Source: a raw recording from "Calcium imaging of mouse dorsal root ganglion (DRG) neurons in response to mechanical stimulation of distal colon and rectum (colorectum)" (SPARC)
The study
The authors keep DRGs connected to the distal colon and rectum ex vivo, in Krebs solution at 32–34°C, and image neurons while the colorectum is stimulated mechanically, then with chemicals, to characterize colorectal afferents and locate them in the ganglia.

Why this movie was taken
It is one of many recordings in a collection across ganglia, mice and stimuli; it was not chosen for what it shows and may be uneventful. T13 ganglion, female, 25.9 weeks, saline group. VGLUT2 sensory neurons express GCaMP6f (brighter when calcium rises); widefield. The stimulus, read from the file name, is probably graded colorectal distension (15 to 60 mmHg); onset times are not recorded. Only a small share of a ganglion's neurons serve the colon. Top: fluorescence as deposited, reduced in size. Bottom: same field, aligned, showing each spot's rise over baseline relative to its surroundings (white 4%), lightly smoothed; it hides field-wide changes, and focus shifts, movement or debris can light it up. Rings or crescents during tissue shifts are probably dust. 175 frames, one in 12 of 2100 kept, about 35 s (timed from this mouse's other recordings); brief events can be missed. Scale unknown.

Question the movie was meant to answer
Does calcium change in any neurons of this ganglion during the recording and, if so, where and when?

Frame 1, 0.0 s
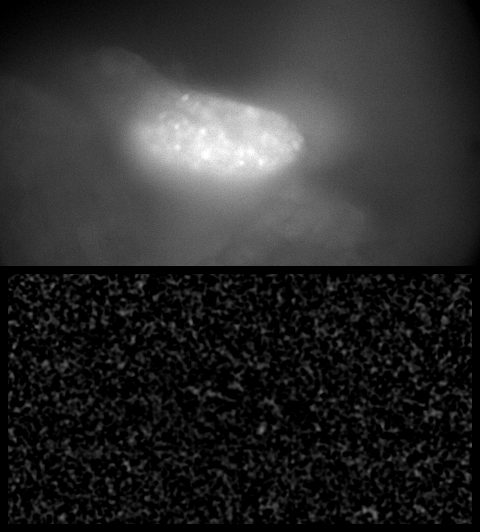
The T13 ganglion sits at rest, its sensory neurons holding calcium low and steady as far as one frame can tell. It is the bright oval, packed with cell bodies that express GCaMP6f under VGLUT2; the fainter tissue at either end is probably nerve or root. Each DRG neuron is pseudounipolar: one branch runs to the periphery, the other to the spinal cord. From other work, colonic afferents at this level travel mainly in the splanchnic nerves, and wall stretch opens mechanosensitive channels in their endings. Spikes then travel toward the cord and can invade the soma, where voltage-gated calcium channels open and GCaMP6f brightens within a fraction of a second, then fades more slowly. Graded distension, if that is the stimulus, would separate low-threshold from high-threshold afferents, probably in only a few cells.

Several somata already stand out, but raw brightness mixes resting calcium with indicator level, cell size and depth, so it does not show firing. The relative-change map is mostly noise. One weak spot coincides with a bright soma at the ganglion's lower edge, opposite its sharp upper border; it may be a small calcium fluctuation or a slight focus difference, and only its later time course can tell.

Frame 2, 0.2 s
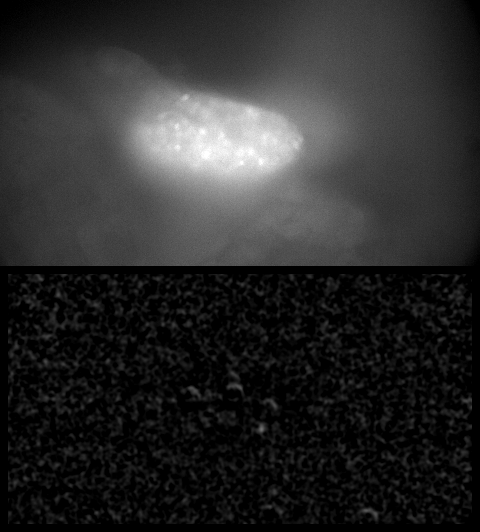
The ganglion's neurons show no convincing calcium response over this fifth of a second, and the tissue holds still as well. Faint arcs, all curved the same way, stand out at several places over the ganglion and also well outside it, where there are no cell bodies. They were already there at 0.0 s, hidden in a grainier map, so they mark where the ganglion is sitting rather than a movement made now. A calcium rise should fill a soma, so these are probably shadows of dust that is out of register with the tissue at its present position. The preparation could be held there by the bath or by tension from the attached colon, but neither can be told from here.

The soma at the lower edge keeps its weak relative signal, about 1.5%, while its neighbours do not share it and the somata do not shift or sharpen together. Slightly raised calcium in that neuron is therefore possible. Without a clear rise and slow decay, it does not count as firing.

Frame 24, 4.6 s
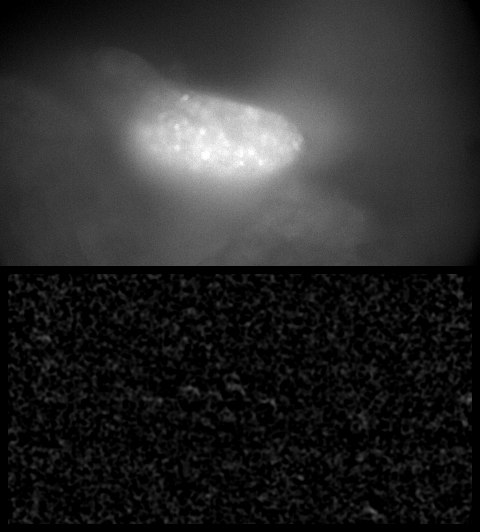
The neuron at the ganglion's lower edge loses most of its weak signal: about 1.5% for the first 0.4 s, then roughly a third of that by 4.6 s, with no new rise. This fits the tail of a small calcium rise that began before or at the start of the recording: channels close, pumps and buffers clear calcium from the soma, and GCaMP6f dims. The arcs attributed to dust keep their place and strength while the spot fades, so the tissue is holding still and a position change does not explain the fading. A small, slow focus change remains possible, because the onset was not seen and the signal was weak. If it was activity, nothing ties it to the colon; it could be spontaneous.

No other neuron shows a compact, sustained rise. The ganglion also sits steadily in one place for these four seconds, so there is no sign yet of a pull through its nerve. Either distension has not begun, or it is not driving detectable calcium entry in the somata in focus.

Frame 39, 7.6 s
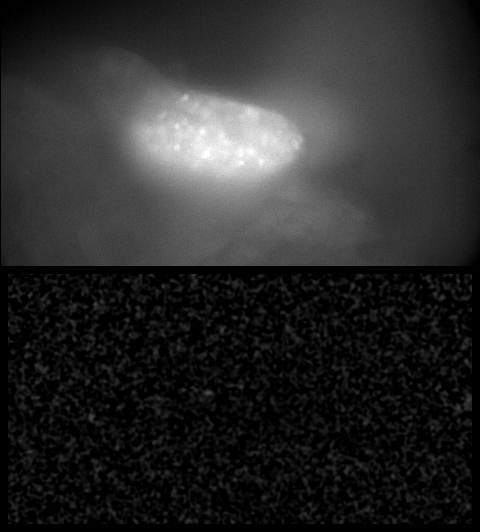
The ganglion leaves the position it had held since the start, while its neurons still show no clear calcium response. From about 4.6 s the arcs attributed to dust weaken steadily and are nearly gone by 7.6 s, so the tissue is creeping to a new place over several seconds. In a second distension recording from this mouse the ganglion also starts to move at 4.6–4.8 s, which points to a timed stimulus rather than chance drift. The first, lowest pressure step filling the colon and tugging gently on the attached nerve is a good guess, though no pressure is recorded.

One faint, compact spot appears mid-ganglion at 7.2 s and persists at 7.6 s, beside a bright soma and close to where an arc had been. A small calcium rise in one neuron is possible, but it is only about 1%, near the noise, and appears as the tissue moves, so it does not count as firing unless it grows and then decays.

The lower-edge neuron has not brightened again. If this is a low-pressure step, it is not yet recruiting detectable afferents.

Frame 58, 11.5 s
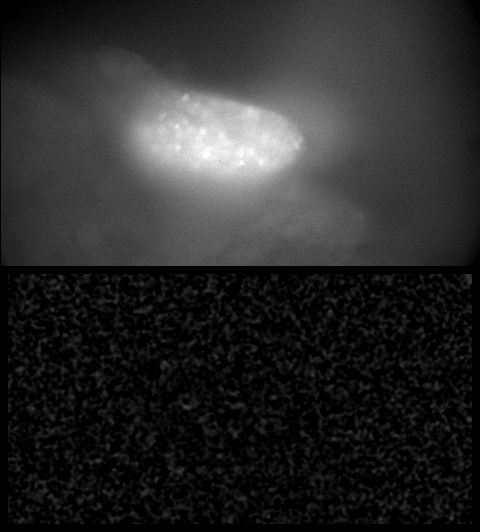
One neuron in the middle of the ganglion has a brief calcium rise, the clearest activity so far. Its soma starts to brighten at 9.3–9.5 s, stands about 4% above baseline from 9.7 to 10.3 s, has lost half of that by about 10.6 s and is back by 11.3 s. The plateau of more than half a second suggests a short burst of spikes invading the soma rather than one, followed by calcium clearance. The glow is round, about one soma across, beside a brighter soma that does not change. A smaller rise of about 1% at 7.2–8.2 s in the same cell remains uncertain.

The ganglion moves at the same time: at 9.7 s it swings partway back toward its starting position, and at 11.1–11.3 s it goes further the other way, when crescents appear on the opposite sides of the former arcs. Movement is a poor explanation for the bright soma, because no other soma brightens comparably and the same cell was much dimmer when the tissue passed a similar position near 5–6 s.

If the swing is a release of colon pressure, the neuron began to fire just before it and peaked just after. In other work, the colon is distended in 5 s steps of 15, 30, 45 and 60 mmHg [PMC6513768], and the interval since 4.6 s would suit a first step. An afferent responding to that step's end is possible; spontaneous firing that happened to coincide is equally so.

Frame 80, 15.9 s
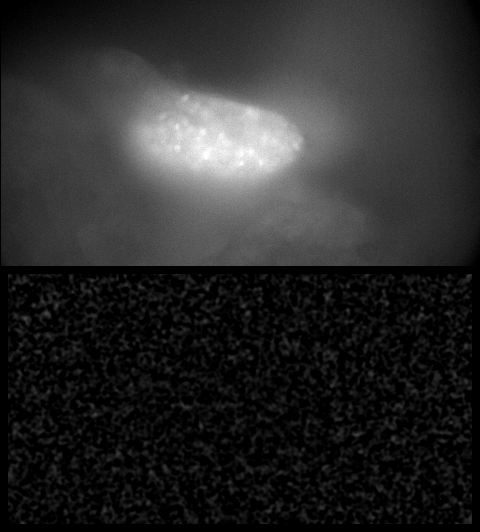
The ganglion is held in a displaced position for the whole of this interval, and its neurons stay quiet. Two thin crescents over mid-ganglion, curved the same way, stay in place from 11.5 s and fade only at the very end; they vary in clarity, but the tissue offset they report is nearly constant. A calcium rise would fill a soma and then decay, so these are probably dust out of register with the shifted tissue. An offset begun at about 11.1 s and held for nearly five seconds suits a second, stronger distension step pulling on the attached nerve, as the pressure steps used in this kind of preparation last 5 s [PMC6513768]. Bath flow is not excluded.

No soma fills with a compact calcium signal, and neither the mid-ganglion neuron nor the lower-edge neuron brightens again. If the colon is under pressure, the mid-ganglion neuron is not behaving like a muscular stretch afferent, which should answer a stronger stretch. In other work, such afferents are rare in the splanchnic pathway, about 10% of its mechanosensitive units, and those adapt faster than their pelvic counterparts [PMC6288476]. A quiet T13 ganglion is therefore no surprise, and spiking in deep cells or single spikes could be missed.

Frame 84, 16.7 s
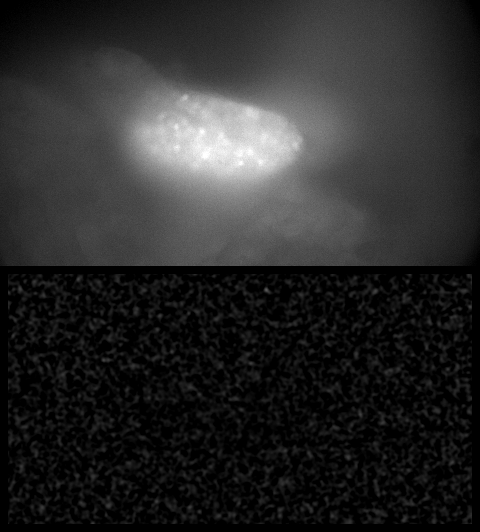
The ganglion lets go of the offset it had held for nearly five seconds: at 16.1 s the tissue swings back, and by 16.3 s a faint arc marks the opposite side of a former crescent. An abrupt return after a steady hold looks like a pull being released, probably the colon emptying at the end of a pressure step. The same swing was seen at 9.7 s, about 6.5 s earlier.

The neurons remain quiet through it: no soma fills with a compact calcium signal. The mid-ganglion neuron fired around the earlier return but stays at baseline during this one, which shows that the movement alone does not create its signal and weakens the idea that it answers every release. The relative-change map is quietest over the ganglion itself, where more light is collected, so a rise of a few percent in a soma in focus, like the one at 9.7–10.3 s, should have shown. Single spikes, or firing in deeper, blurred cells, could still be missed.

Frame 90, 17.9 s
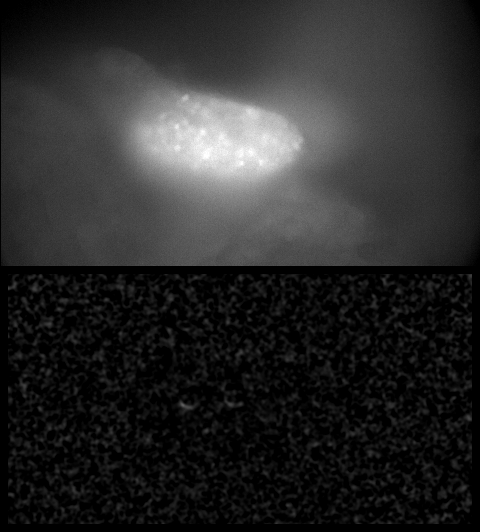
The ganglion waits near its released position until 17.5 s and is then pulled away again at 17.7 s, while its neurons show no calcium response. Faint arcs over mid-ganglion at 16.9–17.1 s fade by 17.5 s, then two brighter crescents appear at 17.7–17.9 s on the opposite sides and curved the opposite way. A soma filling with calcium would brighten as a compact body and then decay; it would not light one rim and then the other. The reversal fits dust shadows exposed as the tissue moves one way and back.

The release lasted about 1.6 s, much like the one from 9.7 to 11.1 s, and the new pull starts about 6.5 s after the last. That regularity favours a controlled stimulus, probably a third pressure step in the colon, over chance disturbance of the bath. No pressure is recorded, so this stays an inference. Neither earlier candidate neuron has brightened again, so the onset of this pull recruits no detectable firing in the somata in focus.

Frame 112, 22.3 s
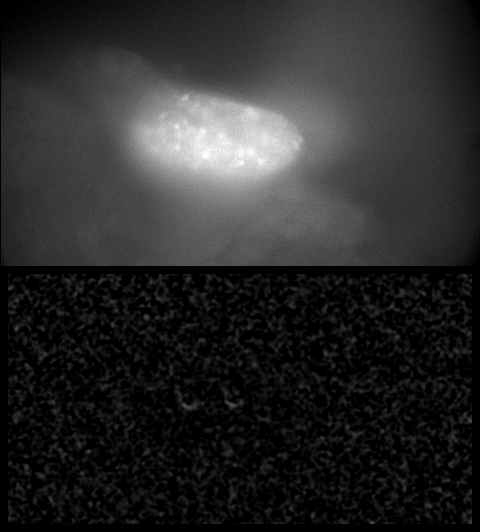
The ganglion is held displaced for these 4.4 s, and its neurons show no detectable calcium response. The paired crescents persist throughout with the same place and curvature, so the tissue is pulled and kept there, as in the hold from about 11.3 to 15.9 s, and slightly further. Sustained firing could also hold calcium up for seconds, but it should light whole cell bodies, not matching rims on two neighbours, so dust shadows remain the better reading.

A second steady hold of about the same length fits a distended colon pulling through the attached nerve better than slow drift or irregular bath flow. On that reading this would be a third, higher step, at a pressure where both low-threshold and high-threshold stretch afferents should fire [PMC6513768].

No soma fills with a compact signal, and neither earlier candidate brightens again. The mid-ganglion neuron has been quiet for about 11 s since its event, so nothing suggests ongoing or repeated firing there. Any stretch afferents in focus are not raising soma calcium enough to detect, or there are none in this plane.

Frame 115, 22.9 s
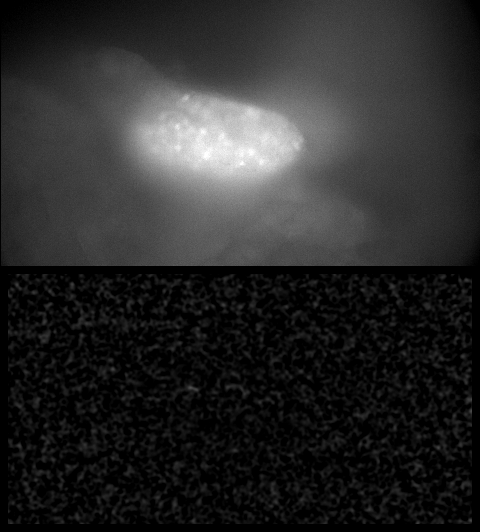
The ganglion swings back at 22.7 s from the offset it had held for about five seconds, and its neurons stay quiet. Both crescents weaken at 22.5 s and are gone by 22.7 s. A short streak then appears on the opposite side of one former crescent, and a fainter arc, curved the other way, appears beside the second by 22.9 s. Calcium clearing from two neurons could dim two signals, but it would not move them to opposite rims, so this is again probably dust exposed by movement.

This is the third quick return, after those at 9.7 and 16.1 s, each about 6.5 s after the last. A pull that is held for nearly five seconds and then released on a fixed schedule fits stepped distension of the colon well; a regular pump in the bath could also do it.

No soma fills with a compact signal during or just after the shift. The mid-ganglion neuron, which fired around the first return, is silent again here, so its event was not a reliable response to release.

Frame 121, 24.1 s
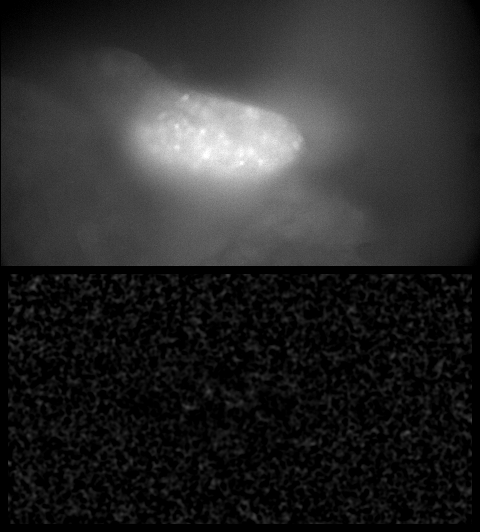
The ganglion rests near its released position until 23.9 s and is pulled away again at 24.1 s. The streak left by the last shift weakens from 23.1 s and is gone by 23.9 s. At 24.1 s faint marks appear on the opposite side of both former arcs, with the same spacing between them. Two cells would not be expected to exchange rims in step, so dust shadows remain the better reading. The release again lasted about 1.5 s and the pull starts about 6.5 s after the previous one, on the schedule expected of a fourth pressure step.

A third faint patch, more compact, appears mid-ganglion at 24.1 s, and it lies on the neuron that had the clear rise at 9.7–10.3 s. A brief, weak second firing of that cell as the pull begins is possible. However, it is about 1.6% in a single frame, less than half the earlier peak, and coincides with the movement, so it does not count unless it grows and decays.

No other soma fills with a compact signal.

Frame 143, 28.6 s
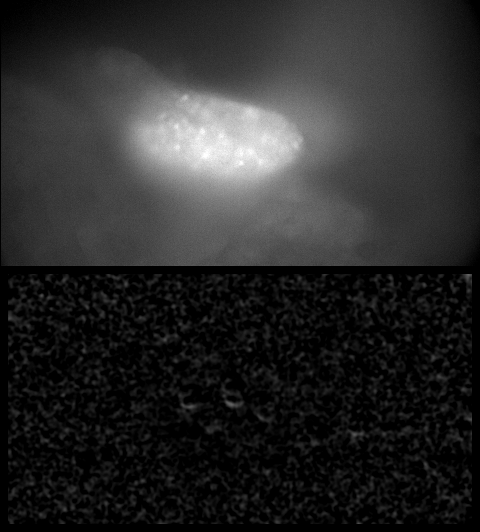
The ganglion is pulled to one side and held there for these 4.5 s, and its neurons show no detectable calcium response. Both arcs are clear within half a second of 24.1 s and keep the same place and curvature through 28.6 s. They match those of the two previous holds, so the tissue is displaced in the same direction, and they are stronger, so it goes further. A fainter third arc accompanies them, and a weak mark appears beyond the end of the ganglion, outside the packed cell bodies. Firing neurons would fill their somata, so dust exposed by movement remains the better reading.

Holds of about five seconds that repeat in one direction and grow are what a rising series of colon pressures would do to a ganglion tethered by its nerve. If so, this is probably the highest step, well into the noxious range. Pressure itself is not recorded.

The patch on the mid-ganglion neuron at 24.1 s is gone by 24.5 s without growing, so a repeat there stays unproven. Neither that neuron nor the lower-edge one brightens afterwards: even the strongest pull recruits no sustained firing in the somata in focus.

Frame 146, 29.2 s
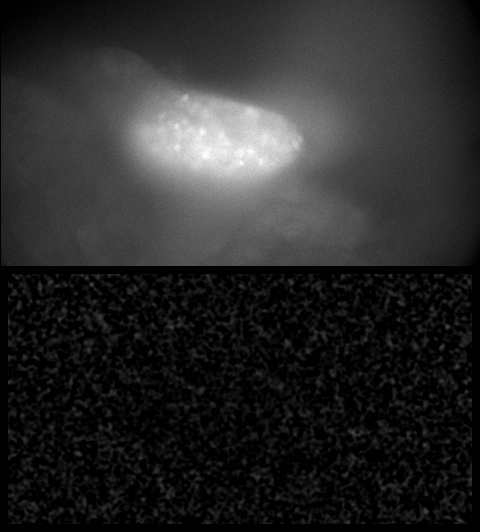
The ganglion swings back at 29.2 s from the offset it had held for about five seconds, and its neurons show no calcium response. Both main arcs are still clear at 28.8–29.0 s and are gone by 29.2 s, along with the third arc. Calcium clearance in separate neurons would leave somata dimming at their own rates, so this is again probably dust whose shadows realign as the tissue returns.

By 29.2 s the map over the ganglion is near noise, and neither earlier candidate neuron is raised, so no somatic signal was hidden beneath the arcs. A third release without a response leaves the mid-ganglion neuron's firing at the first one unrepeated.

The returns at 9.7, 16.1, 22.7 and 29.2 s are all about 6.5 s apart, and the three strong holds before the last three returns each lasted nearly five seconds. That is regular enough to call a schedule. Four pressure steps of 5 s, as used in this kind of preparation [PMC6513768], with short releases between them, fit it best; a cycling pump cannot be excluded from this interval alone.

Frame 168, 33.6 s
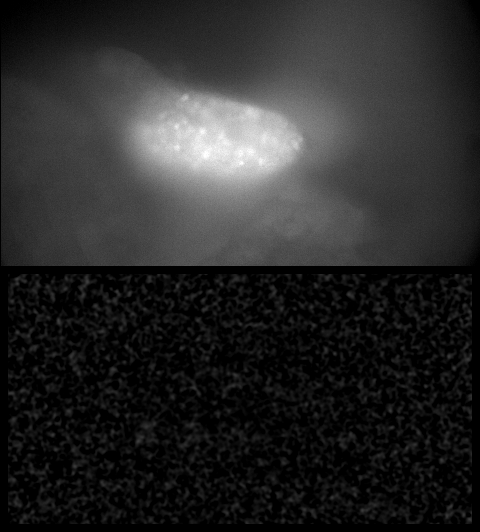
The ganglion stays near its released position for these 4.4 s, and its neurons stay quiet. Only faint arcs come and go over mid-ganglion, much weaker than during the holds. A bath pump or a colonic rhythm with the earlier 6.5 s cycle would have pulled the tissue again at about 30.6 s, and no pull comes. Movement that runs through its steps and then stops is what a finished series of colon distensions would give, so that reading is strengthened over bath flow.

No soma fills with a compact calcium signal, and neither earlier candidate brightens. The mid-ganglion neuron's event at 9.7–10.3 s therefore remains the only clear rise, with one doubtful single-frame flicker in the same cell at 24.1 s. There is also no after-discharge in any soma in focus once the presumed distensions end.

At 33.6 s a very faint patch appears along the ganglion's blurred lower margin. It is broader than a soma in focus and close to noise. Calcium rising in deeper neurons could look this diffuse, but a slight focus or position change at that steep brightness edge is more likely, unless it grows and decays.

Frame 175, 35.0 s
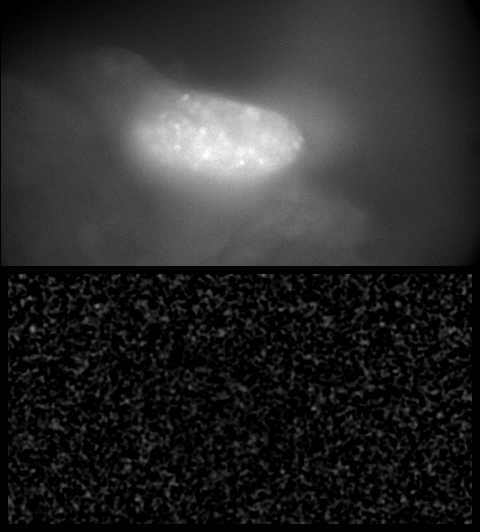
The ganglion's neurons end the recording without a further detectable calcium response. The diffuse patch along the blurred lower margin stays faint and uneven through 34.8 s, neither growing nor showing a clear decay, so a slight focus or position change still explains it better than firing in deeper neurons. At 35.0 s the map becomes grainier everywhere, including where there are no cell bodies, as it was at 0.0 s; this is imaging noise, and it could hide a very weak rise in that last frame. The tissue stays at rest.

Over the 35 s, then, the only clear neuronal event is the brief rise of about 4% in one mid-ganglion soma at 9.7–10.3 s, with a weaker possible one at the lower edge at the start. The colon was probably distended in four steps, judging from the pulls on the ganglion between about 4.6 and 29.2 s. No neuron in focus followed those steps. That fits sparse colonic innervation, since a small minority of somata serve the colorectum even in its main ganglion, L6 [PMC6513768]. It does not exclude afferents that were out of focus or firing only a few spikes.

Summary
DRG neurons carry signals from periphery to spinal cord. Spikes invading a soma open calcium channels, and GCaMP6f brightens, then fades as calcium is cleared. In this T13 ganglion nearly all somata in focus stayed quiet for 35 s. One mid-ganglion neuron gave a clear, brief rise: it began at 9.3–9.5 s, stood about 4% above baseline at 9.7–10.3 s and was gone by 11.3 s. A lower-edge neuron had a weak signal, about 1.5%, in the first 0.4 s, possibly the tail of a small rise.

The ganglion itself moved on a schedule, shown by crescents that are probably dust out of register with the tissue. It sat still until about 4.6 s, crept away until 9.5 s, then was held displaced at about 11.3–15.9, 17.7–22.5 and 24.1–29.0 s. Each hold went the same way and further than the last, with quick returns at 9.7, 16.1, 22.7 and 29.2 s. Nothing followed. This is probably four 5 s steps of rising colon pressure pulling through the nerve.

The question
Yes, in one neuron. Calcium rose in one mid-ganglion soma at 9.7–10.3 s, about ten times the frame-to-frame noise and confined to one cell. Movement does not explain it, since no neighbour brightened comparably and the cell stayed near baseline at the three later returns. It began just before the first return and did not clearly repeat; a single-frame flicker of about 1.6% at 24.1 s, as the last hold began, is doubtful. A lower-edge neuron may have been active at the start. No soma in focus followed the presumed distension steps. Sparse firing, deep cells or events between kept frames could be missed.

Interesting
1. The mid-ganglion neuron fired around the end of the first, weakest presumed step and not at the stronger ones. I am confident the rise is real, but its cause is open: spontaneous firing, or an afferent that adapts or loses its response after one stimulus. All 2100 frames, the pressure trace and repeated distensions would show whether it is time-locked; cutting the colonic nerve would test its origin.

2. The ganglion's movement may report the stimulus. Returns came every 6.5 s, holds lasted nearly 5 s and grew, and a second distension recording from this mouse moved at almost the same times. Another mouse's distension recording shows steps at the later times, while one recording with mucosal flow shows no such series. Published work from this kind of preparation used 15, 30, 45 and 60 mmHg for 5 s each [PMC6513768]. I am fairly sure of this; the pressure record would settle it.

3. No neuron followed the steps. In other work, muscular stretch afferents are rare in the splanchnic pathway, about 10% of its mechanosensitive units, and adapt faster than pelvic ones [PMC6288476]. Imaging deeper planes of this ganglion, with somata labelled from the colon, would show whether such cells were absent, out of focus or silent.

